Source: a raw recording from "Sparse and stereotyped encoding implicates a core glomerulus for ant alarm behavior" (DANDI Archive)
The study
The authors use two-photon calcium imaging in living clonal raider ants (Ooceraea biroi) to ask how alarm pheromones are represented across the glomeruli of the antennal lobe, the brain's first smell centre, and how alike this is between individuals.

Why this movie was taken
It is one of many recordings, each with one odour (alarm pheromone, general odorant or paraffin oil control), collected to compare odours and ants. Here a 60-day-old worker (ObirOrco-QF2, 15xQUAS-GCaMP6s, ie1-DsRed) gets the general odorant isopropanol (48%) from 2.3 to 7.3 s (the archive gives a nominal onset of 3 s). GCaMP6s in olfactory sensory neuron axons brightens as calcium rises. Right antennal lobe; up is lateral, right anterior, but the picture may be rotated or mirrored. Left panel: fluorescence, dim planes brightened. Right panel: largest dF/F among planes against the first two volumes, black 0% or less to white +150%; falls are not shown, and movement or depth drift can cause speckle, patches or bright edges. Maximum projection of 8 of 33 planes (35-140 µm deep, 15 µm apart), so depth is lost. Sideways shifts were corrected per plane; bleaching was not. 40 volumes, 0.83 per second, 0-47.18 s; 0.385 µm pixels.

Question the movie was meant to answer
Does fluorescence in the antennal lobe change around the isopropanol stimulus and, if so, where, when and for how long?

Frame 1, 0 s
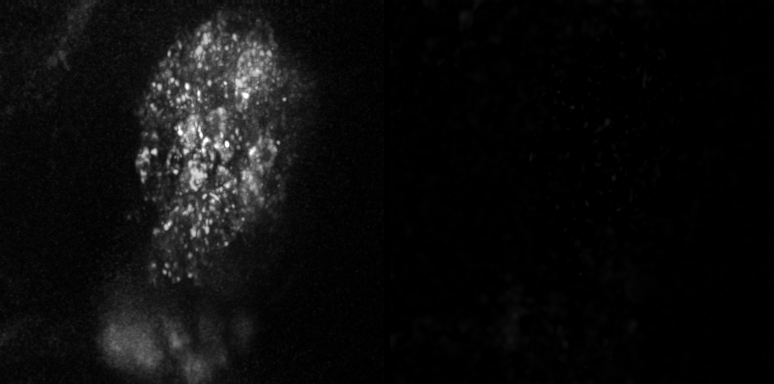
The antennal lobe is at rest here, before isopropanol reaches the antenna. Each olfactory sensory neuron in the antenna typically makes one odorant receptor, which pairs with the co-receptor Orco to form an odour-gated cation channel. When odour opens these channels, the neuron fires, and spikes reaching its axon terminals let calcium in through voltage-gated channels and trigger transmitter release. In insects generally, axons sharing a receptor converge on one glomerulus, so odour identity becomes a pattern of active glomeruli. Clonal raider ants have about 500 of them. Orco-driven GCaMP6s therefore reports sensory input to the lobe, rather than the output of its projection neurons.

The resting indicator fills an oval neuropil with bright puncta and a few rounded, glomerulus-like clusters. The puncta are probably axon swellings or indicator-rich terminals; their brightness reflects expression as well as calcium, so it does not mark active glomeruli. The blurred bodies outside the lobe cannot be identified from this frame.

The dF/F map is almost empty, as expected because this volume is part of the baseline; its faint specks are noise-sized. The test is whether isopropanol, a general odorant with no alarm meaning assumed, recruits a few glomeruli, many or none, and how long their calcium stays raised.

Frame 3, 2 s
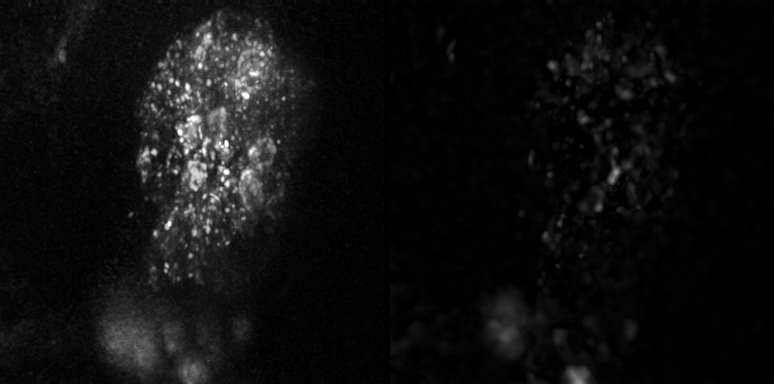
The brain most likely shifted in depth as isopropanol began to arrive, so this is not yet a readable odour response. This third volume was scanned from about the time the stimulus started. The dF/F map, nearly empty a volume earlier, now shows small flecks scattered across the whole lobe and patches over the blurred bodies outside it. Receptor-driven calcium entry should fill whole glomeruli, because the axons converging there share a receptor. Instead, bright puncta have been replaced or rearranged, and rounded glomerulus-like clusters on one flank look more distinct, as if neighbouring tissue has moved into the sampled planes. Muscle contraction, haemolymph pumping or a startle to the stimulus could cause this; the movie cannot tell which.

A small early calcium rise could be hidden beneath, perhaps in the brighter streak near mid-lobe, but that streak is narrower than a typical glomerulus. A real response should settle into glomerulus-sized areas that persist in later volumes.

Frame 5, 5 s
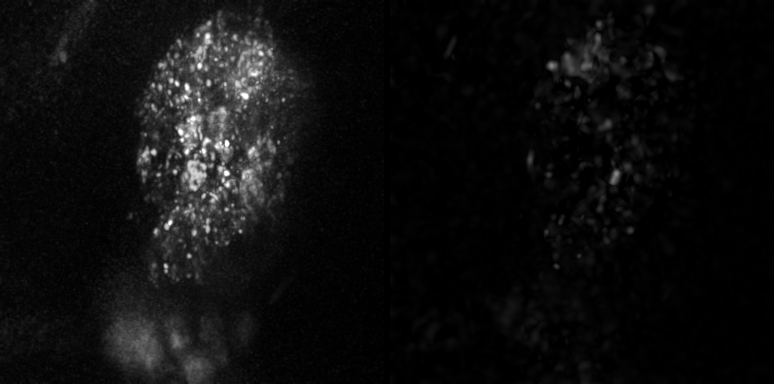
A small group of sensory axons may now be answering isopropanol, with the odour about halfway through its delivery. At the end of the lobe farthest from the blurred bodies (nominally lateral), scattered flecks have merged over two volumes into a patch the size of one or a few neighbouring glomeruli, and it has held or strengthened. Meanwhile the patches over the outside bodies have nearly gone and much of the speckle on the opposite flank has weakened. The outside tissue has therefore moved partly back, but the lobe has not: its puncta still match the displaced view of 2-4 s better than the resting one. A local rise that grows while the outside movement fades is what calcium entering axons of one or a few receptor types would produce, yet the lobe's lasting offset could produce it too.

The evidence is modest: the rise is well below the map's ceiling and averages only about 20% across the patch. The narrow mid-lobe streak persists but has shrunk to a compact spot, which fits a displaced bright punctum better than a whole glomerulus. Most of the lobe shows no convincing increase. A decline of the patch after odour offset would strengthen the case.

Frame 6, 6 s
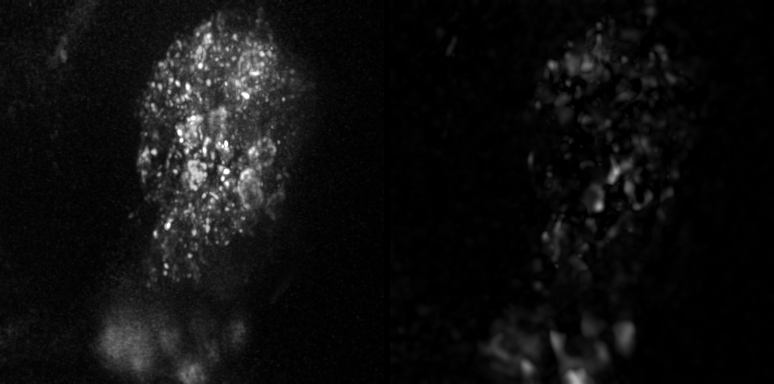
The brain has probably shifted in depth again, with isopropanol still flowing, and this movement hides most of what the sensory axons are doing. The blurred bodies outside the lobe have changed shape and regained strong dF/F patches. On the lobe's flank the rounded, glomerulus-like clusters stand out sharply again, as they did at 2 s. Their dF/F appears as arcs and partial rims, whereas calcium entering converging axons should brighten a glomerulus more evenly. A return of the same view within a few seconds suggests repeated movement, perhaps from muscle contraction or haemolymph pumping, rather than one startle.

A rounded, roughly glomerulus-sized mid-lobe patch with a bright spot at its edge strengthens; a fainter version was present at 2 s, so it too returns with the movement, and displacement is the likelier cause. The patch at the nominally lateral end holds its average strength, although its brightest point dips slightly, so this volume neither adds to nor removes the case for a response there. Between it and the lobe's near edge, two faint adjoining areas have brightened to about 15% dF/F, still too weak to separate from the movement.

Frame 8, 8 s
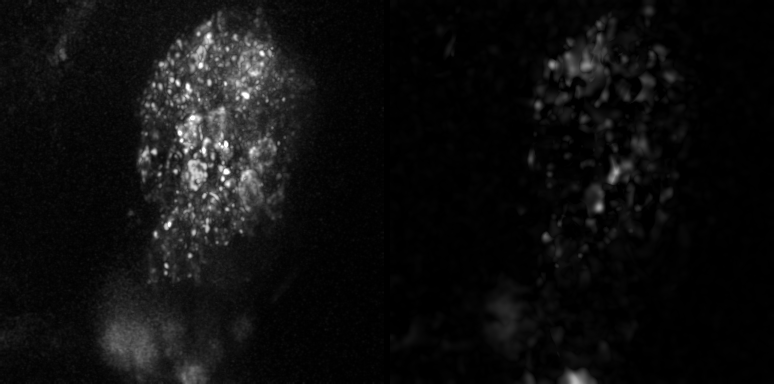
Isopropanol delivery has just ended, and the sensory axons at the nominally lateral end of the lobe may still hold raised calcium. Their patch strengthened modestly near odour offset and remains so about a second later, while movement signals elsewhere fade: most patches over the outside bodies weaken or disappear, and the arcs around the flank clusters shrink. Receptor neurons that keep firing briefly, plus GCaMP6s's slow decay, could carry calcium signal past offset.

The lobe itself has not returned, however. Its puncta remain in the displaced arrangement taken up near 2 s, the flank clusters remain visible in the resting fluorescence, and the mid-lobe patch keeps its bright edge spot, so a lasting depth offset could explain both patches. The two faint areas nearer the lobe's edge hold at about 10-17% dF/F without growing. No broad recruitment of glomeruli is evident. A decline at the lateral end over the next few seconds, without another shift, would favour odour-driven calcium.

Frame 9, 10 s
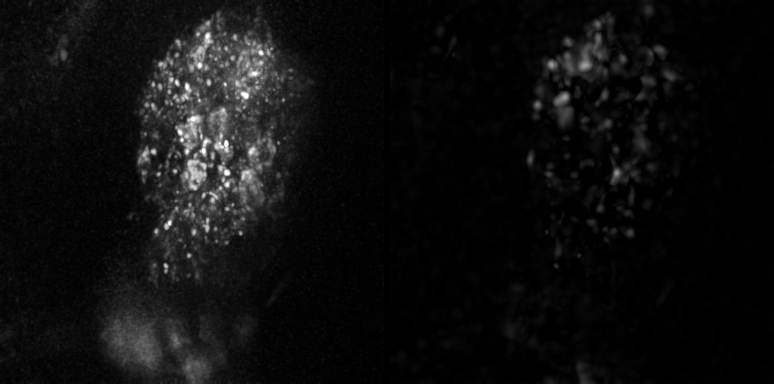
The axons of one or two glomeruli near the lobe's edge have abruptly brightened, about 2.5 s after isopropanol delivery nominally ended. Two adjoining patches, just below the lateral patch, were faint from 6 s and now roughly double to triple in one volume, to about 30-40% dF/F. The smaller is compact; the larger is smooth and could be a small glomerulus. They rise as dF/F over the outside bodies collapses and while the lobe's puncta hardly rearrange, so movement explains them less easily than calcium entering axons of one or a few receptor types. The odour line and antenna could delay a weak response past the nominal offset, but late or spontaneous firing is also possible. A smooth decay would support calcium.

The sensory axons at the nominally lateral end show no recovery: their patch keeps its average strength, which a lasting depth offset would also produce.

The mid-lobe patch and its bright edge spot have faded together with the outside bodies, which supports tissue displacement there. The narrower mid-lobe streak persists, dimmer, so the brain has probably not fully returned to its baseline depth.

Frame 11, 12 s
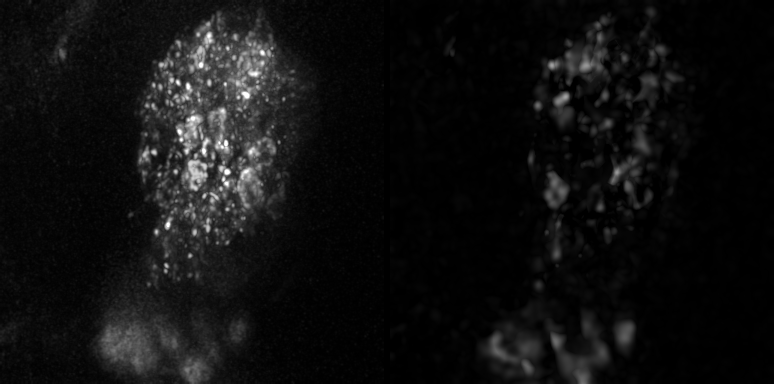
The brain has probably shifted in depth a third time, about 4.5 s after isopropanol ended. The outside bodies regain strong dF/F patches, and the flank's rounded clusters sharpen again with a hooked rim, the same view as at 2 and 6 s. Recurrence without odour fits ongoing body movement, such as muscle contraction or haemolymph pumping, better than a reaction to isopropanol.

Axons in two places do not follow this movement. The two adjoining edge patches peak around 11 s and are only slightly lower now, although the outside bodies have swung from dark to bright. Farther along the lobe's edge, roughly midway, a glomerulus-sized, lobed area brightened at 11 s, about a volume before the outside bodies did, and has doubled to about 25% dF/F. Spontaneous or late firing of axons sharing one receptor could fill it this way. However, planes within a volume are scanned in sequence, so an early movement could reach one depth first.

The lateral patch persists without clear decay, which favours a lasting depth offset over odour-locked calcium.

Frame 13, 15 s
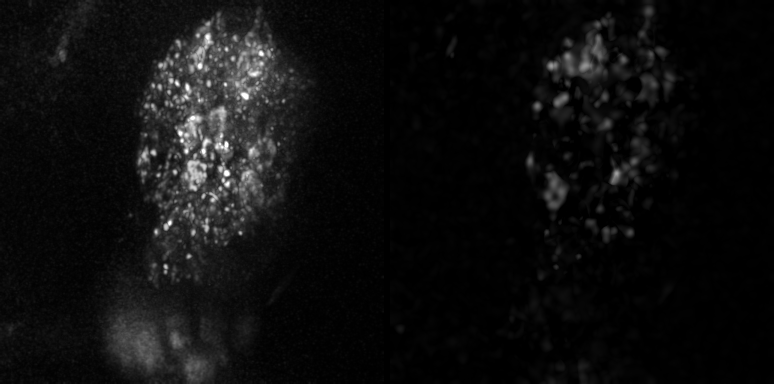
The axons behind the two adjoining edge patches are probably losing calcium: their dF/F declines smoothly from the 11 s peak, by about a third to nearly a half by 15 s. Meanwhile the brain relaxes from its third depth shift: over two volumes the outside bodies lose nearly all their dF/F, and the hooked rim on the flank breaks up as its rounded clusters blur. A steady decay through both the shift and its relaxation is what a weak, late sensory response would leave, though slow drift of one small glomerulus could also give it.

The glomerulus-sized, lobed area farther along the edge barely changes through this return. It is therefore not simply following the movement that brightens the outside bodies, which slightly strengthens the case for late or spontaneous firing in axons sharing a receptor. However, it has held for several seconds without decay, and a lasting local depth offset could do the same.

The lateral patch stays on a plateau, now over 7 s after isopropanol ended. GCaMP6s decay alone should not sustain it that long, so incomplete return or prolonged firing is needed, and incomplete return is simpler. The mid-lobe patch and its edge spot reappeared faintly at 12-13 s and have faded again with the outside bodies, as displaced tissue would.

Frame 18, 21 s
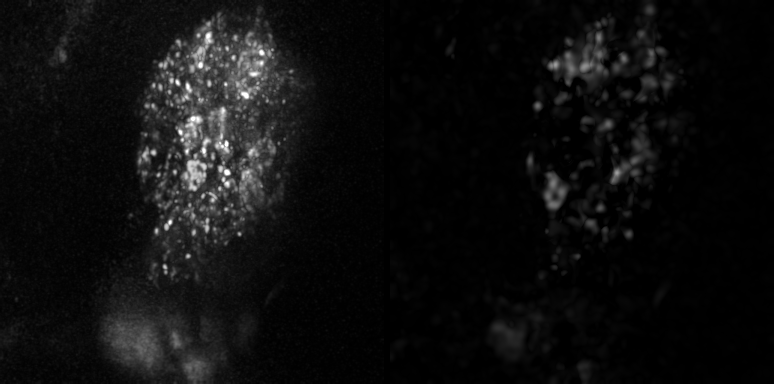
The axons of the two adjoining edge patches have nearly returned to rest: their dF/F keeps falling smoothly and is mostly gone by 21 s, about 10 s after its peak. The brain probably made a fourth, smaller depth shift between 17 and 18 s, and this decay ran through it with little disturbance, which favours a calcium transient in one or two glomeruli over movement.

Several outside bodies brighten briefly around that shift. Within the lobe, a rounded patch with a bright edge spot, probably the mid-lobe pair described before, strengthens with them and fades by 19 s, which again favours displacement over calcium. A different outside body then brightens and is already dimming, so tissue depth is still drifting.

The lobed, glomerulus-sized area farther along the edge keeps its internal dark gaps and rises slowly, by about a quarter, without following the rocking. Sustained tonic firing would do this, but the lobe is also drifting slowly away from its resting view, so a growing local depth offset fits equally well.

The lateral patch also persists, steady on average, almost 14 s after offset. Calcium left from the stimulus should have largely cleared, so this points to incomplete return of the tissue.

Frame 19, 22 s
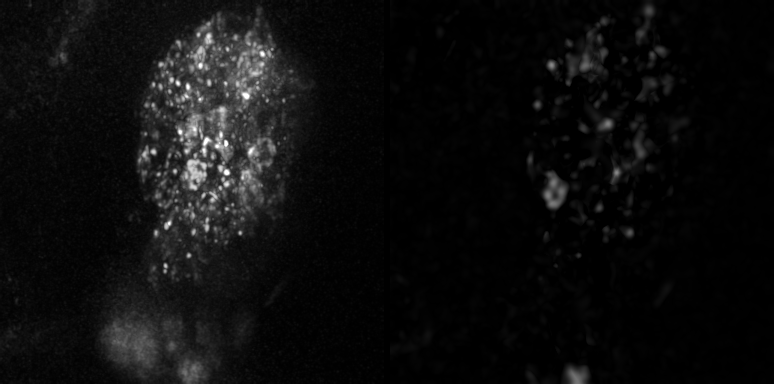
The brain has probably shifted again, about 15 s after isopropanol ended. One outside body loses its dF/F while a neighbour brightens strongly, and a rounded, ring-like cluster, probably a glomerulus, sharpens on the lobe's flank.

The lateral patch, sustained for most of the recording so far, thins and breaks up within this one volume, leaving a few compact spots. Much of the diffuse dF/F on the opposite flank weakens too. Calcium left by the odour would decline gradually after offset, so a sudden late loss alongside moving tissue supports my recent view that displacement held this patch up. An abrupt end to prolonged firing is possible but needs more assumptions.

The lobed area near the edge keeps its shape and dark gaps while its surroundings change. This insensitivity to the shift reopens tonic firing in axons sharing a receptor, although a separate local depth offset remains possible. Either way, its late onset does not link it to isopropanol.

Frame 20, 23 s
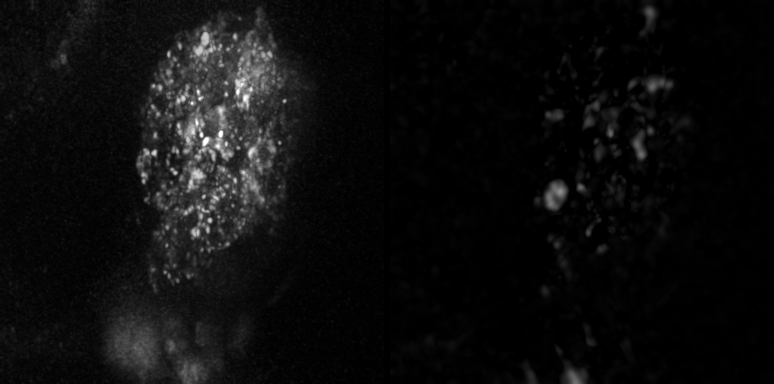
The brain has now made by far its largest single depth shift of the recording so far, about 16 s after isopropanol ended. Many bright puncta across the lobe dim or are replaced within one volume, and the ring-like flank cluster loses its sharp outline. The lateral patch disappears almost completely as this happens, strengthening the view that displaced tissue sustained much of it.

The lobed area near the edge keeps roughly the same dF/F and size, but becomes a smoother oval, its dark gaps partly filled. Such an outline would fit a single glomerulus seen in a different cross-section. My previous note overstated its insensitivity to movement, since its internal pattern has now changed along with the tissue. Raised calcium throughout its axons could keep it bright at different depths, but so could a glomerulus moved into formerly dim tissue. Neither reading ties it to isopropanol.

A broad patch and a strengthened elongated one on the opposite flank arise amid this rearrangement, so they are not clear evidence of new firing.

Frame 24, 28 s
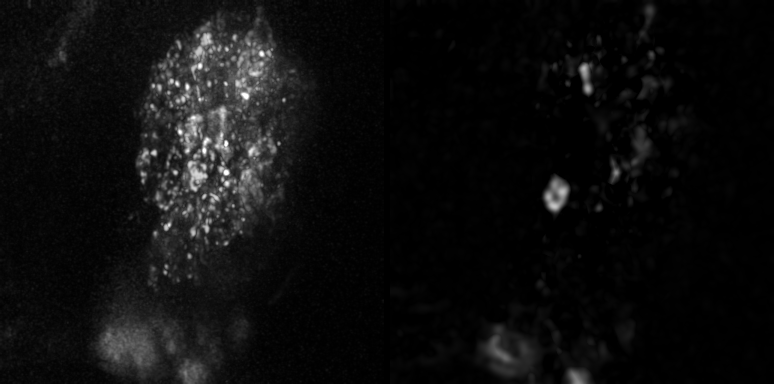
The axons in the area near the lobe's edge probably hold genuinely raised calcium, because their signal survives as the surrounding tissue comes back close to its resting position. From 25 s the lobe's puncta again resemble the view before the odour, more closely around this area than at most times since 2 s, and much of the lobe's speckle fades. Around the area dF/F drops to about 1%, nearly its resting level. Yet the area itself strengthens, from about 24% at 24 s to about 42% by 28 s, and resolves into a closed ring with a dark core where the resting view showed only dim tissue. A purely displaced glomerulus should have faded with its neighbours. A strictly local deformation remains possible, and the onset is too late to call it odour-locked.

I earlier treated rims mainly as signs of displacement, but that was too strict: in honeybees, sensory axon branches lie mainly in a glomerulus's outer region (PMC4148592), so calcium there could also form a ring.

Toward the lateral end, a two-part patch appears at 25 s and strengthens to 28 s. It is narrow, and its surroundings match the resting view less closely, so displaced terminals or firing could explain it. The broad lateral patch does not return with the resting view, which further favours displacement there. The broad and elongated flank patches weaken, as expected of transient displacement. By 28 s an outside body gains a swirled dF/F patch as the lobe begins to move again.

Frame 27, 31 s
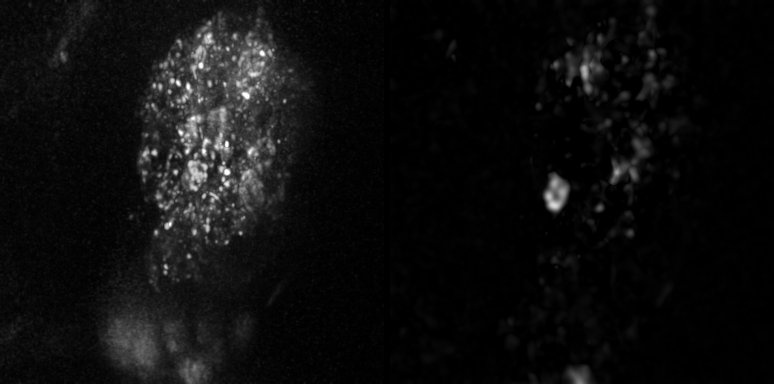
The axons in the ring-shaped area near the edge keep, and then increase, their raised signal while the brain moves again, now more than 20 s after isopropanol ended. Around 29 s the swirled patch over an outside body collapses, much of the lobe's speckle fades, and the tissue around the ring matches its resting view better than at any time since 2 s. The ring still holds nearly 40% dF/F there, when a displaced glomerulus should have dimmed, so tonic calcium in one glomerulus is now the likelier reading. By 31 s it reaches about 47% and its dark core partly fills; part of that further rise could come from the new shift.

Over these two volumes the speckle returns more widely, and a rounded, glomerulus-like cluster on the flank sharpens, as the lobe moves back toward the displaced position it held from 4 to 22 s. The narrow two-part patch toward the lateral end loses its clear outline and is joined by diffuse dF/F resembling the earlier lateral patch. Such a reappearance without odour, together with the old tissue position, further favours displacement over isopropanol-driven calcium there.

The ring's late onset still argues against an odour-locked response.

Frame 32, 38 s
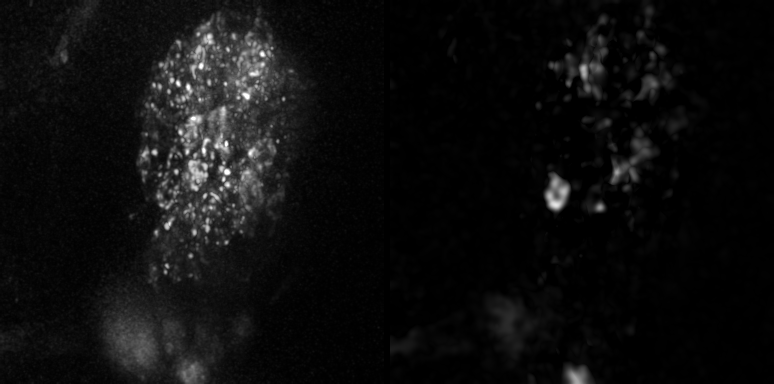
The lobe's sensory axons show no new sustained activity more than 30 s after isopropanol ended, and the tissue has settled close to the displaced position it held before 22 s. From 33 to 38 s most of the dF/F patches, including those toward the lateral end and on the opposite flank, keep the same shape with only small fluctuations, as a lasting offset from the baseline depth would produce.

The ring-shaped area near the edge also holds its intensity and reopens its dark core. At 36 s an outside body briefly loses its dF/F and a small spot beside the ring dims, yet the ring does not, so it again resists a small movement. Steadiness alone cannot separate firing from a fixed displacement, since both would look constant; the ring's survival near the resting view at 25-29 s is the better evidence for calcium.

At 38 s diffuse dF/F appears over another outside body, possibly the start of a further shift.

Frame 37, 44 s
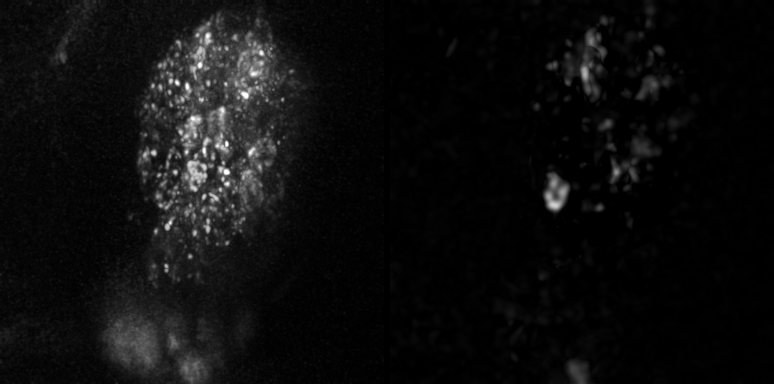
The lobe's sensory axons show no new sustained activity about 36 s after isopropanol ended, and most dF/F patches keep their places with only small fluctuations. The diffuse signal over one outside body comes and goes instead of growing, so at 38 s I was probably wrong to suspect the start of a further lasting shift.

The brain more likely rocks slightly about a settled position. A second outside body and the small spot beside the ring both fade at 40 s, return at 41 s, weaken at 42 s and return by 44 s, roughly opposite to the diffuse signal. Haemolymph pumping or muscle contraction could cause this, but one volume every 1.2 s is too slow to give its true rhythm.

The ring-shaped area does not follow these swings; it only declines slowly, from about 48% to 42% dF/F. Tonic calcium in one glomerulus that is easing or bleaching slightly would do this, and so would slow residual drift. Having appeared only after odour offset, it still gives no evidence of a response to isopropanol.

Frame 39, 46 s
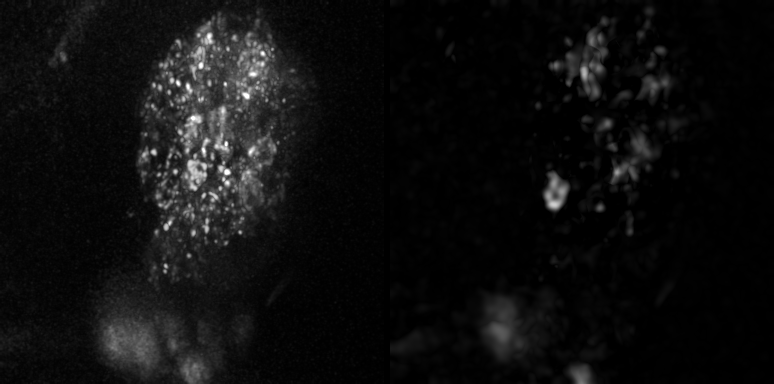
The brain is probably still rocking in depth as the recording ends, about 39 s after isopropanol stopped, and the sensory axons show no new glomerular response. One outside body and the small spot beside the ring lose their dF/F at 45 s and regain it at 46 s, continuing their paired swings. The largest outside body now brightens diffusely with them, so the opposite timing I described at 44 s does not hold; tilt or deformation could move these tissues differently. Patches near the lateral end and on the opposite flank strengthen slightly in the same volume, which fits movement better than firing.

The ring-shaped area again barely changes, consistent with tonic calcium in one glomerulus, although local displacement is not fully excluded. Overall, the movie shows no strong or broad odour-locked rise. The early lateral patch is best explained by movement. The small edge pair that peaked near 11 s and decayed smoothly is the better candidate for a weak, late response. A fall in calcium or activity in unsampled planes could have been missed.

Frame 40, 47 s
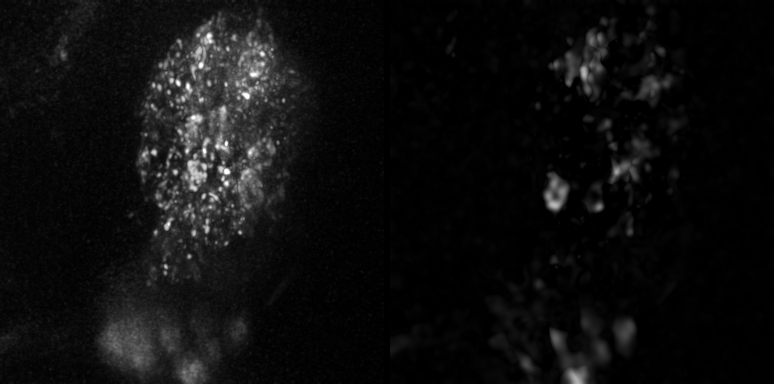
The brain probably shifts once more in the last volume, almost 40 s after isopropanol ended, with no sign of odour-driven input. The largest outside body loses its diffuse dF/F while several smaller ones beside it brighten, and one of these sharpens in the resting fluorescence. That exchange is what tissue sliding through the sampled depths would produce. It also revives the opposite timing I dropped at 46 s, so the relation between these bodies is variable and not fixed either way.

The small spot beside the ring-shaped area gains a faint arc, together outlining a roughly glomerulus-sized oval. The same oval and spot appeared at 6-8 s and 18 s, each time as an outside body brightened, so a recurring tissue position explains it better than new firing.

The ring itself dims only slightly, and the lateral and opposite-flank patches hardly change. Tonic calcium in one glomerulus remains the likelier cause of the ring, and no new odour-locked rise appears.

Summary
Olfactory sensory neurons carry odour information from the antenna to the antennal lobe, where axons sharing a receptor typically converge on one glomerulus. Firing lets calcium into their terminals, so Orco-driven GCaMP6s reports sensory input.

At 0 s the resting lobe shows bright puncta, which partly reflect indicator expression. From 2 s the lobe takes up a displaced position that it keeps until 22 s, while bodies outside it rock, strongly near 2, 6 and 12 s. A nominally lateral patch grows from 2 s to a plateau at about 8-21 s and vanishes at 22-23 s with the largest shift of the movie. Two adjoining patches near the edge, faint from 6 s, rise sharply at 10 s, peak at about 11 s and decay smoothly by 21 s.

A glomerulus-sized area farther along the edge brightens at 11-12 s. It stays bright, as a dark-cored ring, when the lobe comes back near its resting view at 25-29 s, strengthens by 31-33 s and lasts to 47 s. From 33 s the lobe sits near its earlier displaced position and rocks slightly. Lobe fluorescence falls about 8% overall, which could hide weak rises.

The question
Partly. Fluorescence changes around the stimulus, but no strong or broad odour-locked rise occurs. The best candidate for a weak response is the pair of small edge patches, together about 15 by 9 µm: faint from 6 s, about 30-40% dF/F at 10-12 s, halved within about 4-6 s of the peak and mostly gone by 21 s. Their decay ignores the rocking. A similar pair appears at about the same place from 6-9 s in another isopropanol recording from this ant, but not in its 3-hexanone recording; movement complicates the first comparison. Peaking after the nominal offset, they do not prove that isopropanol was the cause. The lateral patch starts during delivery, but it follows the lobe's displacement: it is nearly absent when the resting view returns at 25 s and comes back with the displaced view by 31 s, without odour. The edge ring lasts about 35 s and starts after offset.

The same lobe can show large responses: during 3-hexanone its dF/F spread widely, peaking near 8.5 s. Little response to 48% isopropanol at 60 days agrees with published recordings, in which the mean response was more than 57-fold weaker in workers of 60-61 days than of 15-20 days (PMC11265976). Suppression or activity in unsampled planes cannot be excluded.

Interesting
First, the edge ring is probably one glomerulus with tonic sensory input, its rim reflecting axons concentrated in the outer region, as in honeybees (PMC4148592). Confidence is moderate: at 25-29 s its surroundings return nearly to rest while it stays at about 30-40% dF/F, but local deformation is not excluded. Repeated no-odour recordings with dense, fast z-sampling, a calcium-insensitive reference and reversible antennal silencing would test this.

Second, the edge pair may be a late, weak isopropanol response in one or two glomeruli. Confidence is low to moderate. Randomised isopropanol and paraffin oil trials, with odour arrival measured at the antenna, would test this.

Third, the outside bodies and lobe patches change sometimes together and sometimes oppositely, suggesting that the brain tilts or deforms rather than moving rigidly. Confidence is moderate for movement, low for its cause. Fast structural imaging with recordings of heartbeat and muscle activity could separate haemolymph pumping from contraction.

